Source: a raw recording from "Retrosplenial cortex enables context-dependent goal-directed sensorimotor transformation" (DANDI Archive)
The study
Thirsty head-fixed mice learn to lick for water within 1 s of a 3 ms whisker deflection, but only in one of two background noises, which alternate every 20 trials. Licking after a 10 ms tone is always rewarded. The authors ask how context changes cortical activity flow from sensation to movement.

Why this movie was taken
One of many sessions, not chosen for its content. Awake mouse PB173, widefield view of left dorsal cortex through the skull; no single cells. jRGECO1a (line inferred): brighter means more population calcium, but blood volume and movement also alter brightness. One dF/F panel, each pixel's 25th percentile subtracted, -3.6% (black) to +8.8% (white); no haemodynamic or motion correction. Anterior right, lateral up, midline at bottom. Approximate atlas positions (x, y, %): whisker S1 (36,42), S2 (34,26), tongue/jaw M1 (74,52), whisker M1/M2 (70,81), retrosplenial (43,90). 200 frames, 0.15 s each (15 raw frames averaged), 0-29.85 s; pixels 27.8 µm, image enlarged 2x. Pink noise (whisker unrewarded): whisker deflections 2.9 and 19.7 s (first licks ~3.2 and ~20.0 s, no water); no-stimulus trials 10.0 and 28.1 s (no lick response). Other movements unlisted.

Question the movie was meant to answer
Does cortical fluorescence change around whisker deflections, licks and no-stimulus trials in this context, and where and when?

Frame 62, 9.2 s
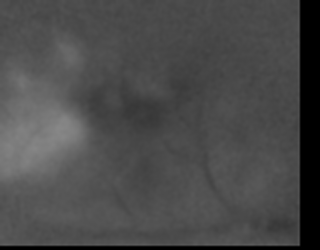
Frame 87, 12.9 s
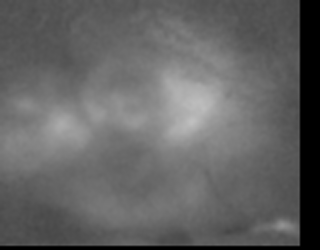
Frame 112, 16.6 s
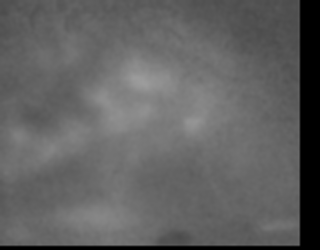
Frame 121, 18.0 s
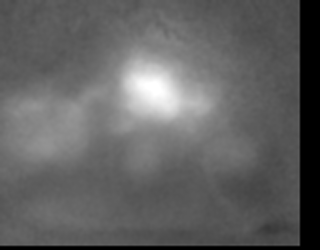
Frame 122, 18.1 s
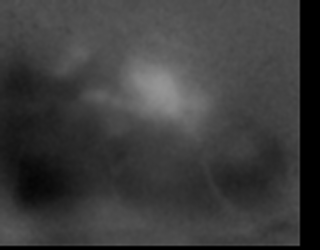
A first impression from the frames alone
Posterior cortex switches off and on as a block, faster than the indicator should decay. Seen: this territory falls by several percent, often to the bottom of the scale, and recovers within one or two 0.15 s steps (5.7-5.85, 14.4-14.55, 18.0-18.3, 19.4-19.65 s). A sharp edge at whisker S1 recurs at 13.5, 14.4 and 19.5 s, while sensorimotor cortex stays near baseline or is active. Known: jRGECO1a half-decay is about 0.4 s (cited in the summary), and blood volume is slower still, so a one-step fall of about 5-6% is hard to explain by a pause in firing alone. Inference: an undersampled rhythm of a few cycles per second with deep synchronous pauses, possibly confined to visual areas, or a fast optical or motion contribution specific to this region.

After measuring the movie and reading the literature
Rear cortex brightness jumps down and up quickly
In 2 of 5 calcium recordings (2 of 4 awake mice), the rear, mostly visual part of the cortex dimmed and recovered within about 0.3 s, often without the whisker area following; this is probably fast neuronal activity of a known kind, but a rhythm could not be shown in the movie examined.

What could not be tested comes first. The movie was averaged to 0.15 s, so nothing above 3.33 Hz can be read, and no 100 Hz frames, field potential, pupil or face video were available. The cause is therefore inferred. The one rhythm test possible here failed.

What is seen is real. Behind whisker S1, the visual and parietal territory drops and recovers from one frame to the next at all four times the reader listed, and 16 such notches exceed 1% in 30 s. Ten of 16 leave whisker S1 and anterior cortex nearly unchanged, but in five of 16 one of those regions dips by over 1.5%. The recurring border lies about 0.6 mm behind the S1 centre and is 0.5-1.25 mm wide, as expected of an areal border blurred by tissue.

Two parts of the description do not hold. First, 'off and on': upward one-frame spikes are nearly as common (12), and a random trace equally fast gives a similar number of notches. The oddity is unusually fast posterior fluctuation: 31% of its power lies above 1.5 Hz, against 9-14% in three other regions. Second, 'faster than the indicator': viral jRGECO1a takes 390 ms to decay to half, but Thy1 mice take 110-180 ms. The fall then needs only about a tenth of resting brightness to be ongoing activity; the line here is inferred.

It occurs in 2 of 5 calcium movies and 2 of 4 calcium mice: also PB174 (7 notches), but not this mouse's other session (0), PB176 (1) or PB185 (0), nor the tdTomato control (0). Unequal display floors and unequal variance do not explain this. Absence in the same mouse on another recording suggests a changing state. Motion or illumination is unlikely, with the limit that the single control mouse did not lick.

The likeliest explanation is neuronal (about 0.85), and perhaps the known 3-6 Hz posterior rhythm (about 0.5). Voltage imaging shows 5-Hz bouts in V1 and retrosplenial cortex, not in barrel or motor cortex (PMC12894671), and wide-field calcium reflects 3-6 Hz local spiking (PMC7758730). Two-frame runs exceed chance in PB174 (p=0.0008) but not here (p=0.13). Retrosplenial cortex joins in 8 of 16 notches here and 0 of 7 in PB174, which weakens the match. Irregular activity and interictal-like events remain possible.

The passages of the source paper that I read do not report this. What is left as new is small: possibly the same activity in jRGECO1a during a whisker task.

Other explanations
1. Irregular fast posterior activity or isolated pauses, without a rhythm (probability 0.25). For: rhythm test not significant here; 14.4 and 19.5 s stand alone; AR(1) noise matches the count. Against: clustered two-frame runs in PB174. Not excluded.
2. Abnormal interictal-like or spike-wave activity in a transgenic indicator mouse (0.12). For: large, fast, in only some recordings. Against: published events in GCaMP6 lines are stereotyped, brief, about 0.1-0.5 Hz; here shapes vary and down and up steps are similarly common. Line unknown, no field potential; not excluded.
3. Motion, illumination, frame timing or stray light (0.08). Against: one territory, opposite sign in S1 in 5 of 16, no duplicates, small shifts, 0 control notches. Limits: the control is one mouse that did not lick, with half the variance, though scaling by SD does not change the result.
4. Blood volume or heartbeat (0.03). Against: one-frame recovery, control, no vessel pattern.
5. Display or averaging (0.02 as sole cause). Percentile subtraction is a constant and cannot make a step; clipping understates depth (3 frames >20% clipped). Averaging 15 frames cannot create area-specific changes but aliases anything above 3.33 Hz into apparent one-frame jumps, so the notch timing and the 'single-step' look are partly made by it. The 30 s excerpt was not chosen for this; how often it occurs in whole sessions is unknown.

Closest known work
NEAREST: PMC12894671 (opened, passages). Wide-field voltage imaging in awake mice: spontaneous and visually evoked 5-Hz bouts in V1 (median spontaneous bout about 0.5 s), co-occurring in retrosplenial cortex, not notable in barrel or motor cortex; evoked cycles are strong depolarisation then hyperpolarisation of the whole V1 pyramidal population. Same: place, fast synchronous troughs, barrel cortex often spared. Differs: voltage, no task; here frequency is unresolved, S1/anterior cortex join in 5 of 16, and retrosplenial did not join in PB174. Left as new, if real: the same kind of activity in jRGECO1a calcium during a whisker task.
PMC7758730 (opened, passages): wide-field GCaMP, 3-6 Hz fluctuations reflect local spiking (muscimol lowers them to about 19%) and fall with engagement; performance effect global, largest in somatomotor cortex.
PMC6181368 (opened, passages): Thy1-jRGECO1a half-decay 110-180 ms against 390 ms viral.
PMC5604087 (opened, passages): interictal-like events in GCaMP6 lines.
PMC8018737 (abstract only): 5-Hz V1 oscillations after visual familiarity. PMC6367010 (abstract only): V1 layers. Einstein et al. 2017 (reference list only): 3-5 Hz V1 membrane oscillations.

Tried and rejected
Duplicated frames: none. Motion: no shift explains the smooth area-shaped drop. Control: no notches, also when scaled by SD. Display floors hiding notches in the other movies: rejected by a common floor. Fall too fast for the indicator: rejected with transgenic decay times. Strict posterior confinement: rejected, 10 of 16. Sharp edge: rejected, 0.5-1.25 mm wide. Rhythm in this movie: not shown (p=0.13; spectrum rises near 3 Hz but Nyquist is 3.33 Hz). A preference for OFF over ON: not shown (16 notches, 12 spikes). Locking to trials: only 3 of 16 notches fall within 3 s after a whisker stimulus, and none of 7 within 3 s of the three rewarded events in PB174; too few for a test. Local OFF periods in waking wide-field data: no direct match in one search.

